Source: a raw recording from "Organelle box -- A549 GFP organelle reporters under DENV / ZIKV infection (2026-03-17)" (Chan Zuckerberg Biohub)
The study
Live A549 human lung adenocarcinoma cells, each well carrying one GFP-tagged organelle marker, were imaged in 3D every 6 hours on a spinning-disk confocal, either uninfected or infected with dengue or Zika virus.

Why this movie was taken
It is one of nine fields of dengue well C2 with this marker, part of a systematic collection; nobody chose it for what it shows. Companion movies show other dengue fields, Zika well D2 and uninfected well A2. Left: GFP-tagged H2BC21, a chromatin marker, as a maximum projection that may not span the cells' whole depth (gamma 0.7, fixed contrast, brightest parts can saturate). Right: label-free phase of the same field, one plane, reconstructed from brightfield. 0.353 µm per pixel. Five frames, at 0, 6, 12, 18 and 24 h after the first; filming began a few hours after virus was added, dose not given. No channel reports which cells are infected. Cells can move, divide or detach unseen between frames. Bleaching, drift and focus are uncorrected. Fields of one well may overlap and are not independent replicates.

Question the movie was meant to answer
Do chromatin, cell number or cell shape change over 24 h in a dengue-infected well, and if so how?

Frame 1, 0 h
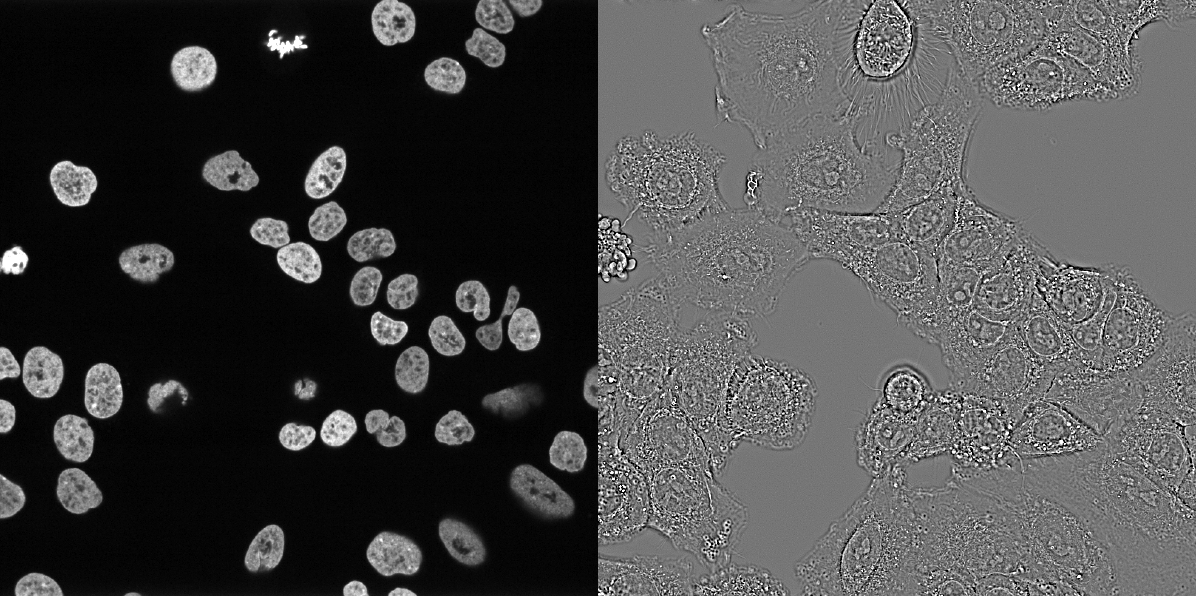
These A549 cells are lung epithelial cancer cells that spread flat on the dish and cluster into islands, and each carries GFP-tagged H2BC21, a core histone built into nucleosomes. The marker therefore reports how DNA is packed: loose in interphase, dense in mitosis or death, and absent from nucleoli, which appear as dark holes. Dengue is an RNA virus that replicates on ER membranes in the cytoplasm, so it could affect chromatin indirectly, through stress, cell-cycle changes or death. A direct route also exists: in liver cells its capsid protein enters the nucleus, binds all four core histones, H2B included, and disrupts nucleosome formation [PMC3164731]. The series asks whether any such effect appears over 24 h.

A few hours after virus was added, the population looks largely healthy and is still cycling. Most of the roughly 47 nuclei, counting those cut by the field's edge, are smooth ovals with finely textured chromatin, in well-spread cells with open space between islands; a few are already lobed or drawn into a narrow neck. One cell is in mitosis, its chromosomes condensed into a bright, ragged plate while its rounded body stays anchored by radiating retraction fibres. A few cells look unusual: a blebbed cell at the field's edge holds compact, very bright chromatin and is probably apoptotic, and a small round cell has a shrunken, cleft nucleus. A taller, granular cell shows only a crescent of chromatin; no vacuole is evident in the gap, so part of its nucleus may simply lie outside the imaged depth. Without an infection marker, none of these can be attributed to dengue; cultures always contain some dying cells.

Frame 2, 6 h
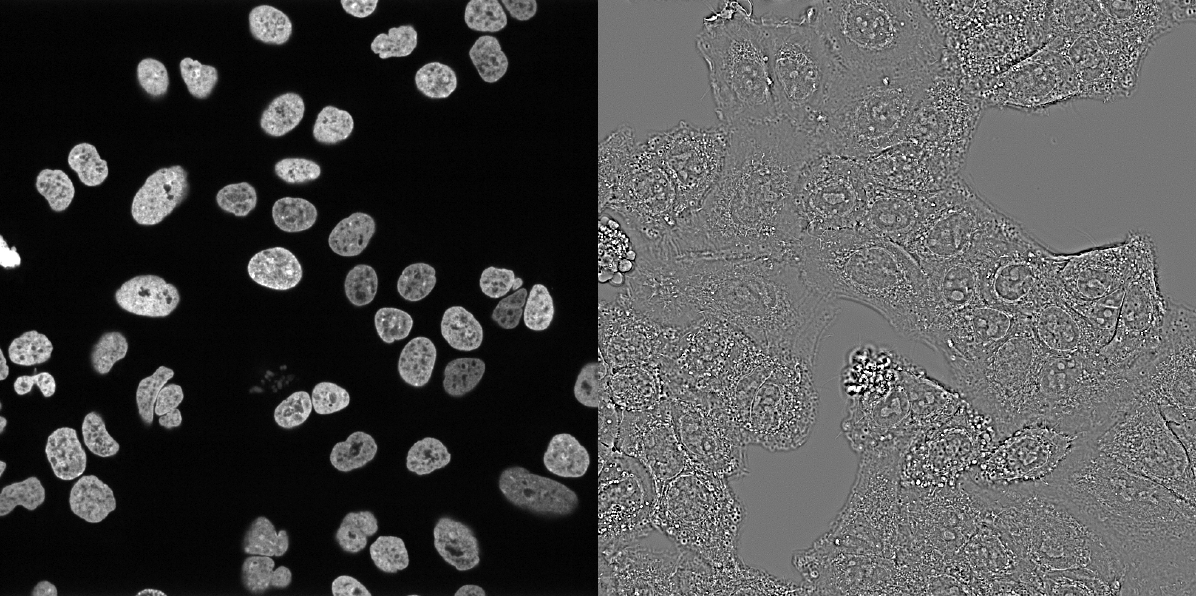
The population keeps growing while one cell dies. The metaphase plate has gone and the rounded cell has flattened back, so it probably finished dividing. Elsewhere several single nuclei have each been replaced by a close pair, including one in the spread cell beside the former mitosis, which suggests unseen divisions. The granular cell with the crescent nucleus also seems to have divided rather than died: at the tip of the same island two lobed nuclei now lie side by side with a fine line, probably a cell border, between them. Nuclei rise from about 47 to nearly 60, and cells cover more of the open space; movement across the field's edges may contribute.

The small round cell with the cleft nucleus has probably gone on to apoptosis: at about its position lies a cluster of blebs holding many small, dim chromatin fragments, as when nuclease-cut, condensed DNA is packaged into apoptotic bodies. The dimness may mean lost chromatin or fragments outside the imaged depth. The compact, bright edge corpse persists.

The lobed nuclei include that pair and an adjacent, probably sister pair near the lower edge, and a dumbbell nucleus with a small chromatin spike lies by the left edge. Such shapes may come from faulty chromosome segregation, common in cancer lines, or from incomplete re-formation after division. Most chromatin still looks like interphase, so there is no population-wide response yet and nothing specific to dengue.

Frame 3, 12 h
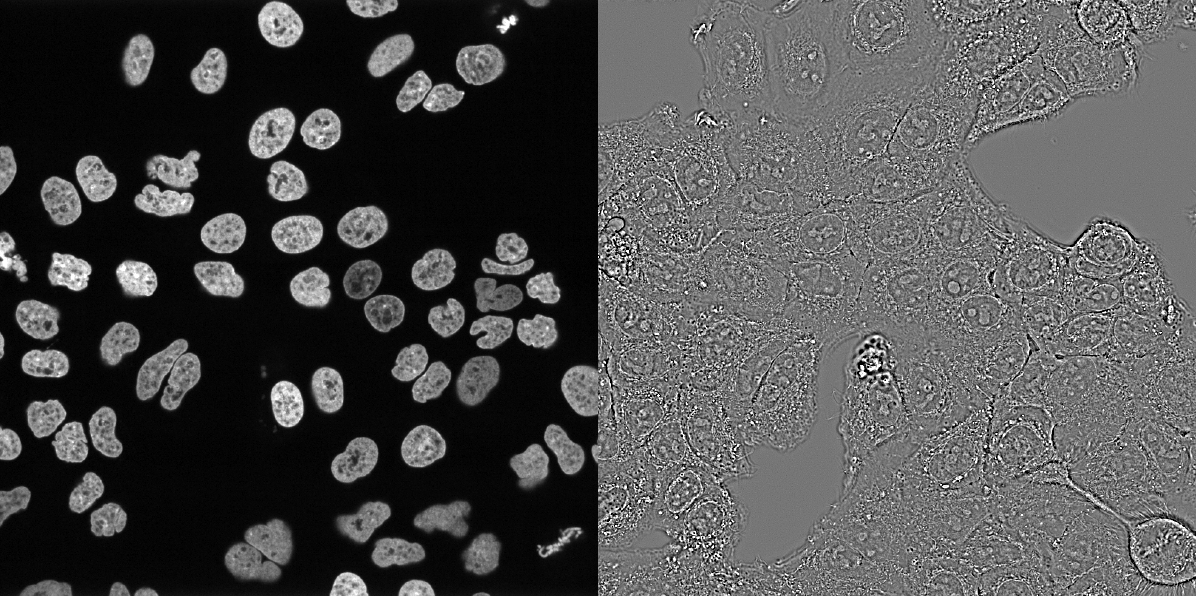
The population is still cycling and crowding. Two cells are now in mitosis: one rounded, its chromosomes in a ragged plate and a long retraction fibre still anchoring it, the other near the upper edge with compact, bright chromosomes. In the left island two large nuclei have each given way to a pair of smaller ones, probably daughters. In the upper-left island the largest nucleus of the 6 h field has been replaced by two deeply lobed nuclei with about the same H2BC21 signal in total, probably its daughters. Nuclei rise from nearly 60 to just over 70, and cells narrow the gaps, though migration into the field may contribute.

About a third of nuclei are now lobed or wrinkled, clearly more than before, and many of these are probably newly re-formed after division. The lower-edge pair has become smoother, so lobing can be partly transient. Near the left edge, the dumbbell nucleus now appears oval, with a faint thread toward its neighbour, perhaps a chromatin bridge left by faulty segregation; its spike at 6 h may have been part of that thread.

Few chromatin specks remain of the apoptotic cell, its shrunken remnant lying against a living neighbour, perhaps being engulfed. The edge corpse is breaking up. Growth still outpaces death, without a clear dengue effect.

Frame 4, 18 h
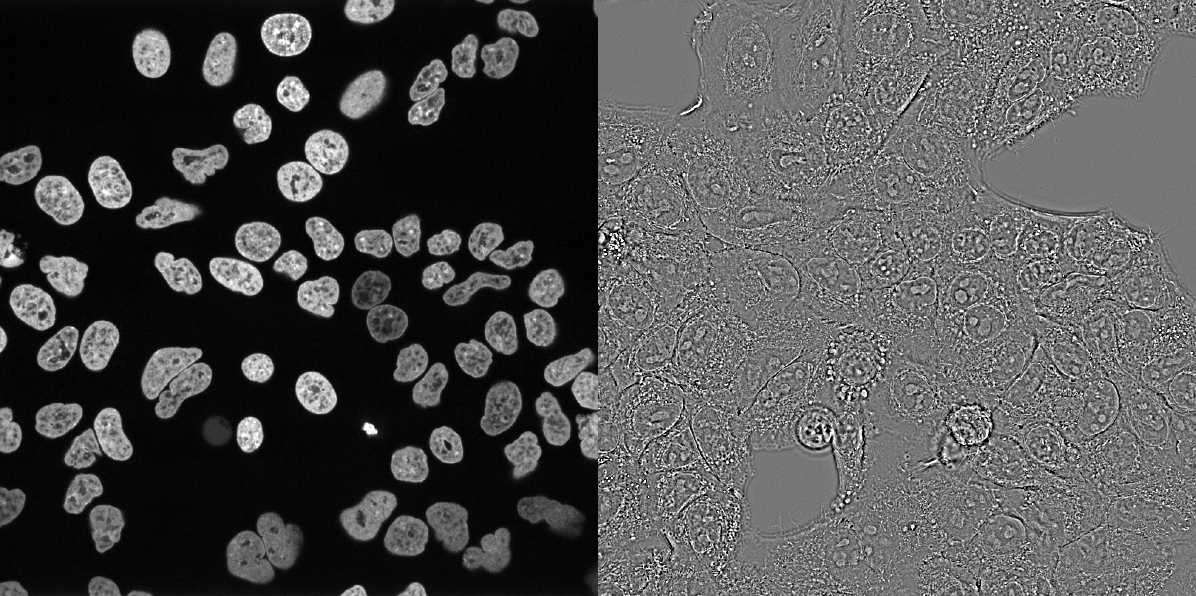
The population is still growing and dividing. Both 12 h mitotic cells have left mitosis, and no clear plate is visible now. In the right island, two larger nuclei appear replaced by close pairs of smaller ones, probably daughters. The living neighbour that carried the apoptotic remnant has probably divided too, since two small, bright nuclei now lie near where its single one was. Nuclei number about 80, a slower rise than before, and cells have spread into much of the central gap.

Where a spread cell with a bilobed nucleus lay, there is now a granular, blebbed, rounded body with a smaller body and fibres attached, and its chromatin shows as a single small, very bright clump. The clump is much smaller than a metaphase plate, so this could be apoptosis. Late division is as plausible, with one compacted chromosome set in view and the other outside the imaged depth, because blebs at the poles are usual in anaphase [PMC8065111]. A second round body, near the old apoptotic remnant, holds only faint, even H2BC21 signal, as if its chromatin were degraded or leaking; it may be that remnant or a newly dying cell.

The two lobed nuclei in the upper-left island remain deformed, so lobing can outlast post-mitotic re-formation. The dim neighbours kept their low signal, probably reflecting low marker expression. Nothing here establishes a dengue effect.

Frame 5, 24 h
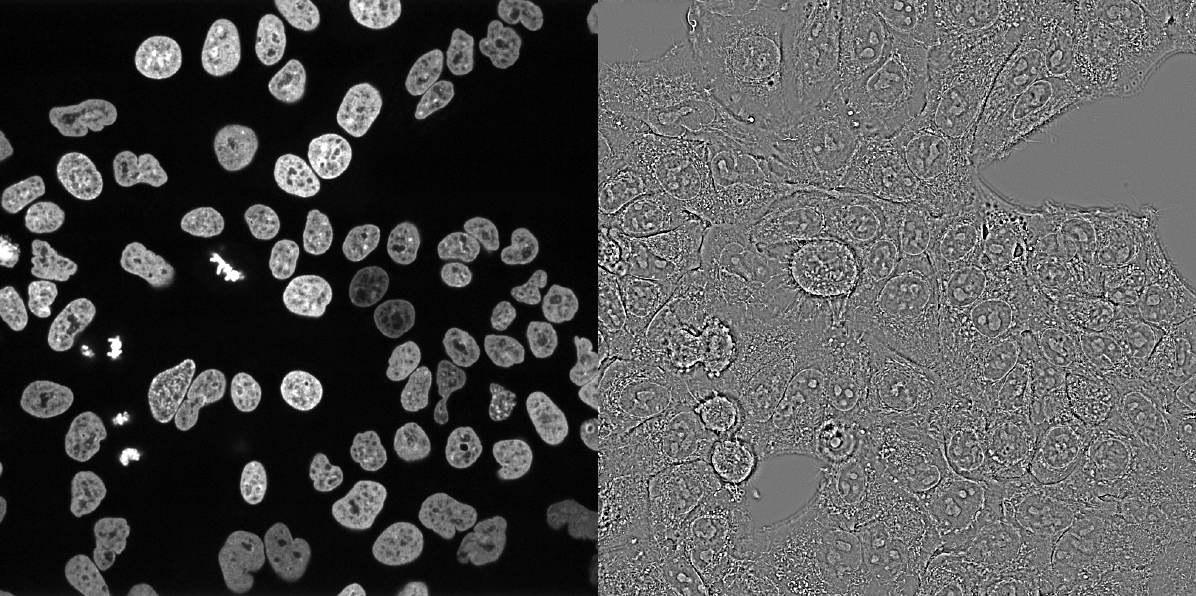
The population is still dividing, with more mitoses caught than at any earlier frame. Near the centre-left, one cell has rounded up around a ragged chromosome plate, still held by retraction fibres, where a large oval nucleus lay. In the left island, two pairs of adjoining rounded cells each hold separate condensed chromatin masses near places where single nuclei have disappeared, so they are probably in late anaphase or telophase; the upper pair is still joined at a deep furrow. Its blebs fit normal cytokinesis [PMC8065111]. In both pairs one mass is smaller and dimmer, more so in the upper, probably because part of it lies outside the imaged depth, though missegregation remains possible. One of the two closely apposed nuclei nearby has turned coarsely granular, perhaps early prophase condensation; a small speckled nucleus in the right island could be prophase or early death.

The rounded cell with the bright clump at 18 h has probably divided rather than died. Two small, lobed nuclei with nearly equal H2BC21 signal now lie beside its place in flattened cells, while the neighbouring nuclei are otherwise accounted for, and no corpse remains there. The dim round body is still present but shrunken and has lost nearly all its H2BC21 signal. Nuclei number about 85, rising more slowly, while the lower gap shrinks. Lobed nuclei persist. Over 24 h, growth continues with a few deaths and without evident mitotic block or mass cytotoxicity; this field alone cannot tie anything to dengue.

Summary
A549 cells grow as an adherent sheet. They compact their chromatin and round up to divide, then flatten again, and the tagged histone H2BC21 reports that packing. Nuclei rose from about 47 at 0 h to 58 at 6 h, 72 at 12 h, 80 at 18 h and 85 at 24 h, through division and perhaps immigration, while cell-free area fell from about 20% to 7% of the field. A metaphase at 0 h had resolved by 6 h, and two mitoses at 12 h had resolved by 18 h. At 24 h there is one clear chromosome plate, plus two probable late divisions.

Death stayed rare. A shrunken cell at 0 h had fragmented by 6 h, probably by apoptosis, and was a remnant by 12 h; an edge corpse broke up slowly, and a round body at 18 h lost nearly all its signal by 24 h. A rounded, blebbed cell with a small bright clump at 18 h looked apoptotic but was probably dividing, because two small nuclei in flattened cells lay beside its place at 24 h. Most nuclei kept ordinary interphase texture throughout. Lobed nuclei were present from the start and became more common at 12 h.

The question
Partly answered. Cell number clearly changes, rising about 1.8-fold over 24 h with slower growth after 12 h, perhaps because cells crowd. Cells become packed as gaps shrink, and individual cells round up to divide or die. Chromatin changes in individual cells: plates at 0, 12 and 24 h, apoptotic fragments at 6 h. By outline, lobed nuclei went from roughly one in seven at 0–6 h to a third at 12 h and a quarter afterwards. There is no evident population-wide condensation, mitotic block or mass death.

The companion fields do not reveal a dengue effect. Uninfected and Zika fields also gained nuclei by about 1.8- to 2.2-fold, with mitoses in uninfected fields too. Lobed nuclei occur in all three conditions. They are most frequent in two other dengue fields, but those were already high at or soon after the first frame, and the ranges overlap. One well per condition, unmarked infection, different starting densities and focus loss in the uninfected fields leave a modest effect undetectable, and six-hour gaps hide division and death rates. A direct effect is conceivable, since dengue capsid binds core histones in liver cells [PMC3164731]; infection staining in replicate wells would be needed to test it.

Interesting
1. The granular cell with a crescent nucleus at 0 h was probably dividing or about to: two lobed nuclei occupy its place from 6 h and can be followed to 24 h, with a probable cell border between them. At the end only one is coarsely granular. If this is early prophase, sister cells have drifted apart in cycle timing within a day. Moderate confidence; a membrane label and phospho-histone H3 would test it.

2. Both late-division pairs at 24 h have unequal chromatin masses, and the 18 h cell showed only one. The two nuclei near that cell's place at 24 h carry H2BC21 signal within about 10% of each other, so incomplete depth coverage of tall, rounded cells is a likelier cause than missegregation. Moderate confidence; full z-stacks every few minutes would settle it.

3. The round body at 18 h holds faint, even H2BC21 signal, without nuclear texture, which is nearly gone by 24 h though the body persists, shrunken. Chromatin may have been degraded inside a dying or engulfed cell, or leaked through a failed membrane. Low confidence, because its origin is uncertain; a DNA dye, a membrane-impermeant dye and a lysosome marker would distinguish these, and viral antigen staining would test a link to infection.

